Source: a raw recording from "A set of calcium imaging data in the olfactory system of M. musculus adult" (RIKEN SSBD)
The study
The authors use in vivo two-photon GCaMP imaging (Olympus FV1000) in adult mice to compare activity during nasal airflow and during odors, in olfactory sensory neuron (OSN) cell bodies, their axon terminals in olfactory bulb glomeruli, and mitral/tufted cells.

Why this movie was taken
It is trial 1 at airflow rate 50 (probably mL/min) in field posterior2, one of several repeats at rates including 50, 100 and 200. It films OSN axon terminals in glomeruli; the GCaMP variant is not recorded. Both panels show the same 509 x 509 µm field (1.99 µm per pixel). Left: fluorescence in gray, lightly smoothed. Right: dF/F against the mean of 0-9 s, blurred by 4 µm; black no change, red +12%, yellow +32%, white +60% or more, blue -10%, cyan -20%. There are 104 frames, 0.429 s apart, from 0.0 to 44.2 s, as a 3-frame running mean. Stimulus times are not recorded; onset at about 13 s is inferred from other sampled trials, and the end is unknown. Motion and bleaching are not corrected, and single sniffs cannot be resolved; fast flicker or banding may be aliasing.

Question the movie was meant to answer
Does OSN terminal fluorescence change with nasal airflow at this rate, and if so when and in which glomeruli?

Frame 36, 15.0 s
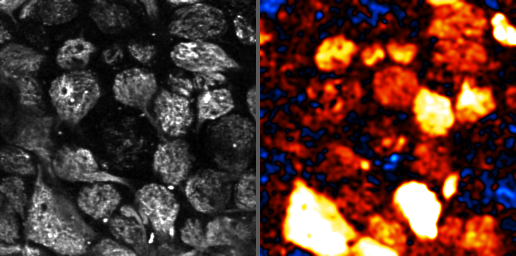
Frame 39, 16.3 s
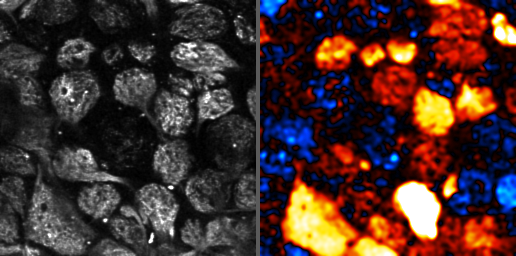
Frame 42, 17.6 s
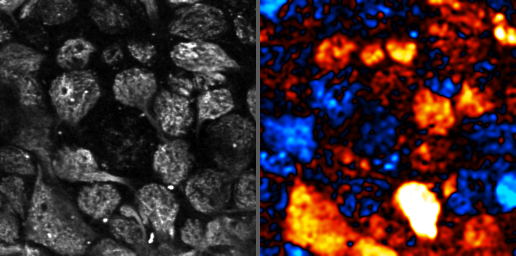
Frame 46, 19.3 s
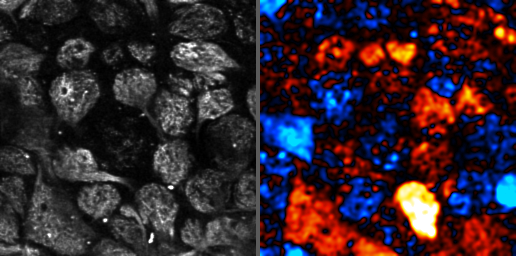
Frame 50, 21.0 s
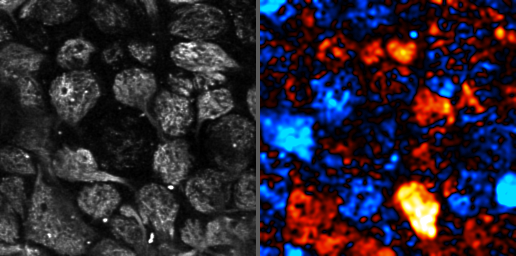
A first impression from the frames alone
Deep, border-limited calcium losses that lag the excitation and start to lift only after about 24 s. Frames: the right-edge glomerulus is already negative at 15.0 s and the dim left territory by 16.3 s. Both reach about -20% or beyond at 19-24 s, when most positive responses have largely decayed, then recover at 25-32 s. Nearby unresponsive glomeruli stay near baseline, which argues against bleaching. Inference: terminals with tonic, breathing-linked input lose it for as long as the stimulus lasts, or presynaptic inhibition holds calcium entry down. The lag speaks against inhibition that simply scales with current activity in the excited glomeruli. Blood absorption and focal depth shift are not excluded.

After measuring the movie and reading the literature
Some smell-nerve terminals dim during presumed airflow
In one field of a mouse olfactory bulb, two patches of smell-nerve endings lost roughly a fifth to two fifths of their glow during a presumed airflow in all six recordings examined, and brightened again after it seemed to end; that airflow itself or a fall in calcium caused this is not proven.

What is missing comes first: no calcium-insensitive reference, no zero-flow trial, no breathing or stimulus trace, no second mouse. A fall in calcium, its link to airflow, and its cause are therefore inferences.

What is seen is robust. The right-edge glomerulus and the dim left territory darken in 6 of 6 movies of one field. In the main movie both fall about 41% in linearised display units; the reader saw about 20% because the colour scale clips there. The reader's third example, the round neighbour, is weak: 10-17%, passing threshold in 4 of 6. Before the stimulus, no comparable patch exists in any movie.

The borders are sharp, about 12 um, around the right-edge glomerulus and on one side of the left territory. The left territory's top border is soft, 18-36 um, so 'border-limited' is only partly right.

Losses begin after the excited glomeruli rise: 0.2-1.3 s later at the right edge and about 1.5-2.5 s later on the left, where a small rise usually comes first. The slow fall matches how an excited glomerulus decays after offset, so the lag alone says little about presynaptic inhibition. Recovery begins at 23.4-25.6 s, near a decay kink at 23.2-23.6 s in an excited glomerulus. I infer that the losses lift when the stimulus ends. Recovery is incomplete in some movies, down to -14% at the right edge.

Could processing produce it? There is no projection: each movie is a single plane. The 3-frame running mean blurs onsets by about a frame, so sub-second lags are uncertain, but it cannot make a patch go dark. The unknown black level of the gray panel may inflate percentages; the right-edge loss still exceeds the clip limit in the other panel. The baseline window creates no such patches before the stimulus. Only six of the eight listed movies were examined.

Artefacts are unlikely but not excluded. Neighbours move in opposite directions and in-plane drift is at most 0.25 px. Against me, the change is nearly multiplicative, as blood absorption would be, puncta failed as references, and texture correlation falls to 0.77-0.90 at the right edge, although excited glomeruli show the same.

On cause, evidence conflicts. Losses hold while one excited glomerulus fades tenfold in 5 of 6 movies, and the right edge is no deeper at rate 200; but the top-left corner is deeper there, and another excited glomerulus stays active. I favour reduced sensory-neuron firing (45%) over bulbar presynaptic inhibition (30%).

Mild dorsal suppression with clean-air pressure changes is published, as are inhibitory odour responses in these terminals. The probable source paper could not be read. This is a repeatable new case of a known kind.

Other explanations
(1) Presynaptic (GABA-B, D2) inhibition from excited glomeruli, about 30%. For: loss follows excitation; the top-left corner is deepest at rate 200 (-0.41 against -0.25 to -0.35), as scaling would predict, though the field drifts. Against: from 15 to 23 s one excited glomerulus falls at least tenfold in 5 of 6 movies (only about twofold at 200) while losses deepen or hold; at 200, with more sustained excitation, the right edge is no deeper and the left is shallower. Not decisive: another excited glomerulus stays at +0.7 to +1.5, and slow calcium decay itself makes losses lag.
(2) Loss of breathing-linked tonic input (the reader's): inside the best explanation, untested without a breathing trace.
(3) Blood absorption, about 12%. For: near-multiplicative change (slope 0.54-0.63). Against: 12 um edges, flat neighbours, early onset, size.
(4) Focal shift or motion, about 6%. For: texture correlation drops from 0.98-0.99 to 0.92-0.96 (left) and 0.77-0.90 (right edge). Against: the excited glomerulus shows the same drop (0.76-0.89), so calcium alone can do it; in-plane drift <=0.25 px.
(5) Bleaching, <1% for the main loss, which recovers; a slow drift may add to the incomplete recovery.
(6) Post-excitatory undershoot: possible for the left territory and the heart-shaped glomerulus; unlikely for the right edge.
(7) Out-of-focus or neuropil light may explain the early small rise.
(8) Processing: see full report; cannot make the losses.

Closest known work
Nearest opened: PMC6768483, wide-field OSN OMP-GCaMP6f with clean air and vacuum; the dorsal bulb 'only shows mild response suppression, particularly by intermediate changes in pressure'. Same: OSN input, clean air, reduced dorsal signal. Differs: averaged z-scores offset to a no-flow-change condition. Left as new, in the passages read: individual glomeruli with a deep, repeatable loss that turns back near stimulus offset, in two-photon images of one field.
PMC7335155 (opened): OSN glomeruli and somata with odours; inhibitory responses, easier to detect in glomeruli, and GABA-B/D2 suppression named as an alternative. Differs: odours at constant carrier flow.
PMC13116878 (opened): basal glomerular calcium in awake mice, lowered by nostril plugging; shows there is tonic activity to lose, but there airflow raises it.
PMC8578712 (opened): suppressed mitral/tufted responses persist under GABA-B block; an output-cell result.
PMC6597857 (opened): clean-air inhalation suppresses some superficial tufted cells; also output.
Opened, nothing decisive found: PMC9352350, PMC7073388 (sets negative values to zero in its maps), PMC12506969.
Not opened: Inagaki et al. 2020 Cell Rep (odour inhibition in OSNs, cited); Wu et al. 2017 (PMC6596515) and PMC7443284 are not in the open collection.

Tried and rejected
Bright puncta as calcium-insensitive references: failed; some are near saturation and those in the heart-shaped glomerulus fall 15-23% with it. Multiplicativity test: does not separate calcium from absorption. Rate dependence: conflicting directions (left shallower, top-left corner deeper, right edge unchanged at 200) and one movie at 200, so no claim made. The top-left corner's baseline falls over movies (0.267 to 0.121) while the field shifts up to 3.75 px, so its trend is not interpretable. The off-responding glomerulus rises +56 to +67% in five movies but only +23% at 200, from a higher baseline. Its rise starts at 22.3-24.9 s, in two movies before the offset inferred from the kink, so offset time is uncertain by about 1 s. Vessel diameter and out-of-plane motion were not measured, glomeruli were not segmented or counted, and movies 100_2 and 100_4 were not opened; almost no calls were left for these.

